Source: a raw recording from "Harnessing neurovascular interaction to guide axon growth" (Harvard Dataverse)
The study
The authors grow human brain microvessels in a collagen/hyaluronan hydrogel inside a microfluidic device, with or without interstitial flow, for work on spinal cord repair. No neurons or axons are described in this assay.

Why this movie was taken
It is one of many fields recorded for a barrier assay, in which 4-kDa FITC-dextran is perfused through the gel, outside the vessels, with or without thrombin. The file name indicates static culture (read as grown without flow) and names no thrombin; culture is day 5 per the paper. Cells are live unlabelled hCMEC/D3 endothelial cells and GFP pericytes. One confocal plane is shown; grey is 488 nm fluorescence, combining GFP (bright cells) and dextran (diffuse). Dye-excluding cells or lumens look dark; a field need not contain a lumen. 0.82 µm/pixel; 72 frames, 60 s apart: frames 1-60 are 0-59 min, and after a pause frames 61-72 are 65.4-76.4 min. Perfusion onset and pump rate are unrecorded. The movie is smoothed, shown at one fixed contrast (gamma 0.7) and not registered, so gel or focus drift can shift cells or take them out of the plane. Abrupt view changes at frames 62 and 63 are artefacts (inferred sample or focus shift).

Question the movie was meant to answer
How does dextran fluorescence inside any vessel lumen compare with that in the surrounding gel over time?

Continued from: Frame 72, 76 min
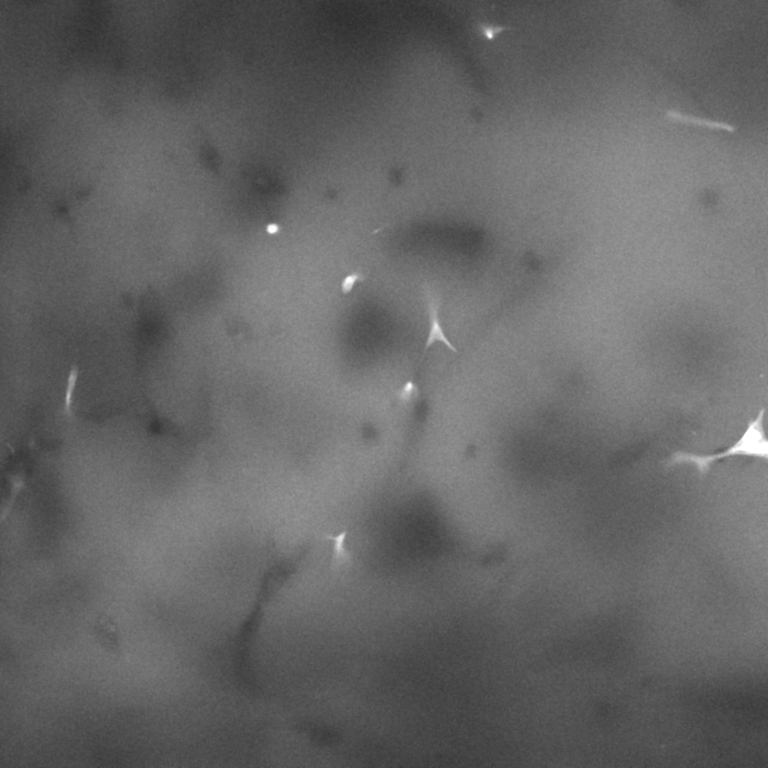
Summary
This gel models the brain microvessel wall: hCMEC/D3 endothelial cells should form sealed tubes, GFP pericytes should support them, and 4-kDa dextran supplied from outside tests the seal. Times here follow the recorded frame spacing, which runs up to 4 min behind some note labels. Dextran was already faintly present at 0 min, strongest toward the lower left. It then filled the matrix from the lower side upward: half of the 59-min rise was reached in about 3 min along the lower margin, 9-11 min beside the branched pericyte and 14-15 min near the upper margin. The lower and left gel was close to level by about 40 min, but the right and upper gel still crept up through 59 min. Over the recording pause the gel brightened by a further 3-8% in most places, and from 65 to 76 min it was flat or fell slightly. The delay across some 500 µm fits diffusion of a molecule this size, with any pumping contribution unresolved.

As the gel filled, dark bodies and strands stood out, probably endothelial cells or cords excluding dye. They brightened early on, as out-of-focus dye could explain, and then kept nearly steady contrast. Pericytes did not migrate on their own, but thin processes of the upper and branched pericytes faded while cell bodies brightened, most simply by slow axial drift. Cells moved together in a graded way, so the gel was deforming. At 66 min a different plane passed through most of the view. The same cells returned at 67 min, so that change was displacement, not a cellular response.

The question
Not at all: I could identify no lumen, so there is no inside to compare with the gel. The movie gives only the outside half of the measurement: beside the branched pericyte, gel fluorescence reached 90% of its 59-min rise after roughly 25-40 min and was steady only from 65 to 76 min. The arched body and rounded patch remain at roughly half to two-thirds of the brightness of the gel beside them. That makes a space freely open to the gel unlikely, but solid cell clusters and tightly sealed spaces would look alike, because no wall is resolved. The rounded patch rises from about 0.48 to 0.53 of the gel between 23 and 76 min, but other dark bodies darken relative to the gel over the same time, so the drift in plane is too large for this to be called leakage. The 66 min frame shows another plane and must be left out. Even with a lumen, a leak would need care: hCMEC/D3 monolayers form only moderately tight barriers in other work [PMC7449095].

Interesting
1. The gel strains slowly. From 0 to 76 min the left-hand spindle moves about 27 µm, the branched pericyte about 10 µm and right-hand cells only about 3-6 µm. The left edge moves at roughly 0.5 µm/min over the first 23 min and about 0.3 µm/min later. In another field of the same static replicate, the gel's edge advances about 40-50 µm into what looks like the dye-filled channel, also fastest at first. Swelling, supply pressure or cell traction could drive it. I am confident of the deformation, not its cause. Embedded beads, with the pump off or myosin inhibited, would separate these.

2. The branched pericyte's lower arm ends near a small GFP body at the top of a dark strand. This may be pericyte-endothelial contact, though overlap in depth is possible; confidence is moderate to low. From 41 min on the body becomes several times brighter and more compact, its half-brightness area falling from about 120 to 30 µm², as expected of something coming into focus. Z-stacks with endothelial and basement-membrane staining would test contact.

3. Two pericyte processes are lost from view. The upper pericyte's, over 80 µm long at 0 min, fades progressively without recovering and is a short stub by 59 min; the branched pericyte's lower arm, nearly 40 µm long, is under 20 µm by 76 min. Both cell bodies brighten meanwhile, the branched cell's opposite arm brightens, and the small GFP body sharpens, so a slow one-way change of plane is likelier than retraction; confidence is moderate. Time-lapse z-stacks with a membrane label would decide.

